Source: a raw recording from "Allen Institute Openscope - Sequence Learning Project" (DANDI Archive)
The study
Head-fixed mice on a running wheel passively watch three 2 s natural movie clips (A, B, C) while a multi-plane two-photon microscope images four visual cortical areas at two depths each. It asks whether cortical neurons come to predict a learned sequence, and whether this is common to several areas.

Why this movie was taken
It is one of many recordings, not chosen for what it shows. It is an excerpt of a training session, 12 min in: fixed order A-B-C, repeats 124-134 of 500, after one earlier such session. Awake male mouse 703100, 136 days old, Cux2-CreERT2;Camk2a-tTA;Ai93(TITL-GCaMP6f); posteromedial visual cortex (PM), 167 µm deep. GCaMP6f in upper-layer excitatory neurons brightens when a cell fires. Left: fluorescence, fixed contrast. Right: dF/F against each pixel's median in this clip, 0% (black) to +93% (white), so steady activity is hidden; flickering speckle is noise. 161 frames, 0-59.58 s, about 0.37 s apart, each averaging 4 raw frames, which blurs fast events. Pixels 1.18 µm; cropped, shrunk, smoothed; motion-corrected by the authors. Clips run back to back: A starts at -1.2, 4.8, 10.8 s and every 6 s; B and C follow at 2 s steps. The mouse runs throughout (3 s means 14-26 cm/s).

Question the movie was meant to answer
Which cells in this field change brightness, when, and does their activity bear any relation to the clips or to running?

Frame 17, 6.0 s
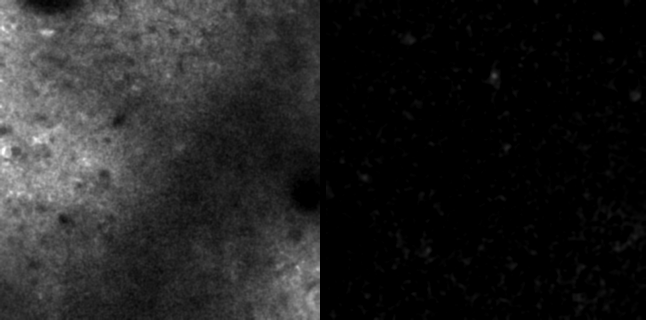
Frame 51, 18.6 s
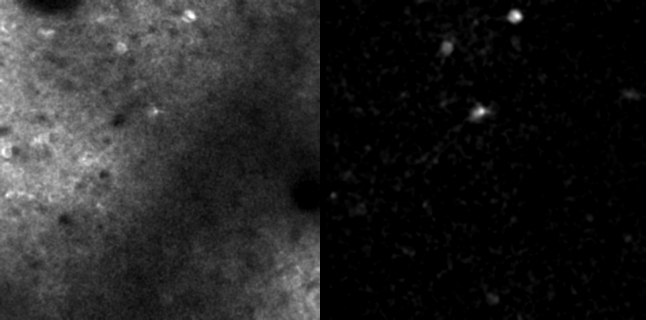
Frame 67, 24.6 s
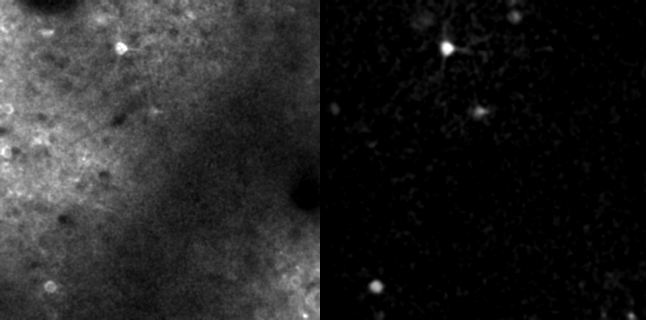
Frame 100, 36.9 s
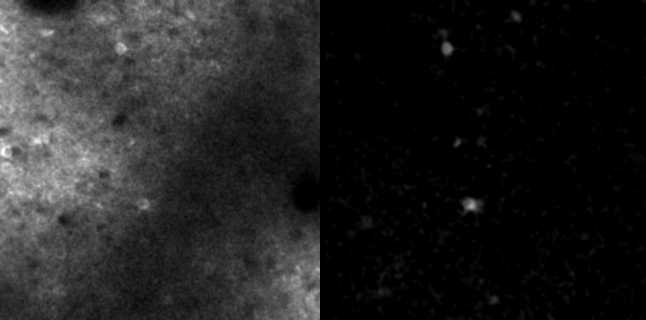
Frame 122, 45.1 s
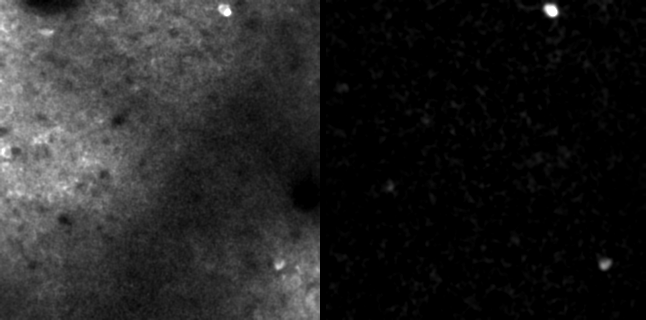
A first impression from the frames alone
A temporary ensemble joins the relay for about 15 s while other members drop out, so the set of active cells seems to change in epochs. Seen: the left-side pair is strongly active at 13.4, 15.3, 21.2-21.6, 25.3 and 27.2 s. It is not strong in any sampled frame before 13 s or after 28 s; only one member glows weakly, at 39.1 s. An upper-right corner cell is saturated alongside the pair at 13.4 and 25.3 s, both 0.5-0.6 s into B, but is dark at the same phase at 37.2 and 49.2 s. In the same period the lower-right neuron misses B near 14.2 s and is absent or faint at 20.1, 27.2 and 32.0 s, although it fires in B at 2.2 and 8.6 s and from 38.4 s onward. The upper-left neuron is also weak (15.6 s) and then silent (21.4 s) within this window. The pair still follows the clips: its left member leads early in B and its right member is strongest in C. Inference: the clips set when cells may fire, while a slower process lasting tens of seconds sets which cells take part. Independent cell-by-cell noise would not cluster like this, but ten cycles cannot exclude chance.

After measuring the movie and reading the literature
Two neurons answer a repeated film only briefly
While a mouse watched the same six-second film over and over, two nearby brain cells answered it strongly for three repeats in a row and then mostly stopped, but no stable larger group switched with them, and one minute of recording cannot rule out coincidence.

The deciding tests, over all 500 repeats and with eye tracking, cannot be run on this one-minute excerpt. What can be tested supports a narrow version of the first reader's account.

Seen: two neurons on the left, about 62 µm apart, hardly respond in the first two repeats of A-B-C, fire strongly in the next three, and fade at the following one. Most of their firing comes about half a second after B or C begins. The exit is incomplete: the left cell fires alone at 39.5 s and the right one weakly at 57.3 s. Peak values are lower bounds because bright pixels clip in the display.

Only these two of 37 units show the pattern at every threshold tried. A third sometimes qualifies, but which one depends on the threshold. The reader's other members do not fit. The upper-right cell answers B in cycles 2, 4, 7 and 9. The lower-right cell fails twice during the epoch but fires fully at 25.7 s, and the upper-left cell returns at 27.6 s, both while the pair is still active. Their correlations with the pair have the signs the reader expected, without being significant.

The imaging looks sound: shifts of at most 0.15 px, and unchanged quiet-frame images, resting brightness and running range. Frame averaging cannot make a six-second pattern; a short excerpt can make chance clustering look like an epoch.

Is it luck? With each cell shuffled independently, p ranges from 0.004 to 0.35, lower still before shared processes are merged. Keeping the cells' coupling and shuffling only the order of repeats gives 0.05 to 0.36. Cells covary more than independent noise predicts (p<0.001), so the reader was right to doubt pure independence. But the evidence that this is organised in epochs is weak, and without the pair no window stands out.

In the same field a day earlier, in random order, the left cell fired once and the right one not at all. None of four other movies shows a convincing recruited group, though two show some slow similarity between neighbouring cycles.

Inferred: gain varies from repeat to repeat, partly shared, and two cells with similar clip times were in a high-gain stretch together (about 60%). A change of gaze or arousal remains untested. Gain signals that target subsets and persist over presentations are described in macaque V4 (PMC4758958), and movie responses fixed in time but variable in gain in mouse V1 (PMC8397750). What might be new is only an instance in mouse PM, in two cells. I found no paper from this dataset.

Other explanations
1. A subset-specific gain signal lasting tens of seconds (the reader's idea, narrowed to the pair): about 20%. For: three adjacent cycles, independent-shuffle p as low as 0.004, coupling beyond independence. Against: one epoch, two cells, no stable third member, joint-shuffle p 0.05-0.36.
2. A gaze, pupil or arousal change for some cycles: about 17% as main cause. Could explain the misses of lower-right and upper-left cells near 18.8-24.8 s. Untested; running does not track the epoch, but is given only as 3 s means.
3. Tissue movement or focus change: under 3%. Images and resting brightness unchanged and lower-right and upper-left cells reach full amplitude inside the window. An axial shift too small to alter the image is not excluded.
4. Signal spread between the two cells: rejected. About 62 µm apart; LP1 0.68 against LP2 0.04 in cycle 6.
5. Display processing: cannot create the on/off pattern. Measurements used the left panel, so the median baseline of the dF/F panel is not involved. Averaging 4 frames blurs timing within about 0.37 s, not 6 s cycles. Clipping does hide true peak sizes. The 60 s excerpt can make chance clustering look like an epoch, which is the main remaining concern.

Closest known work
NEAREST: PMC4758958 (opened at passages), V4 population gain. Inferred modulators target subsets of neurons and are correlated over successive stimulus presentations, beside slow drifts of minutes to tens of minutes. Same: a subset's gain persisting across neighbouring presentations. Differs: attending macaque, spikes, long sessions. Left as new: only a possible instance in mouse PM under a repeated film, in two cells.
PMC8397750 (opened at passages), mouse V1, repeated natural movies: brief episodes fixed in movie time but variable in gain, with cells sharing trial factors. Differs: V1; focus on weeks.
PMC9481246 (opened at passages): behavioural state changes similarity between movie repeats. Differs: population similarity, not recruited cells.
PMC8397766 (opened at passages): drift of movie responses in V1 across sessions, weeks.
PMC8376248 (opened at passages): stable and transient ensembles; 'transient' means seen in one session only.
PMC10956720 (opened at passages, mostly abstract and references): spatially correlated deviations unique to each trial.
PMC4534383 (abstract only): multiplicative and additive shared variability.

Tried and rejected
- Focal-plane, motion and resting-brightness change: rejected.
- Running: no difference between epoch and other cycles.
- Upper-right cell as a member: rejected (fires in cycles 2, 4, 7, 9).
- Lower-right and upper-left cells dropping out for the epoch: rejected as a shared event; both fire fully in cycle 4.
- Longest runs over 17 intermittent cells: p=0.23; three single cells below 0.05 are uncorrected.
- PC1 on raw ROIs (0.353) was inflated by shared processes; 0.289 after merging. My first account, that among 24 large responders it hung on one odd cycle, was too simple: it is lost on dropping cycle 3 (p=0.42), 1 (0.25) or 7 (0.19).
- First window count (4 of 48) counted one process group twice; redone with 37 units.
- My reading of the pair's r=0.80 as strong coupling: weakened by its rank.
- Left-edge ROI (3,117) also rose at 13.4-21 s; at the crop border, not counted. Processes at (99,20) overlap but outlast the epoch.
- rec_16015108 not opened (V1, random order, failed segmentation).

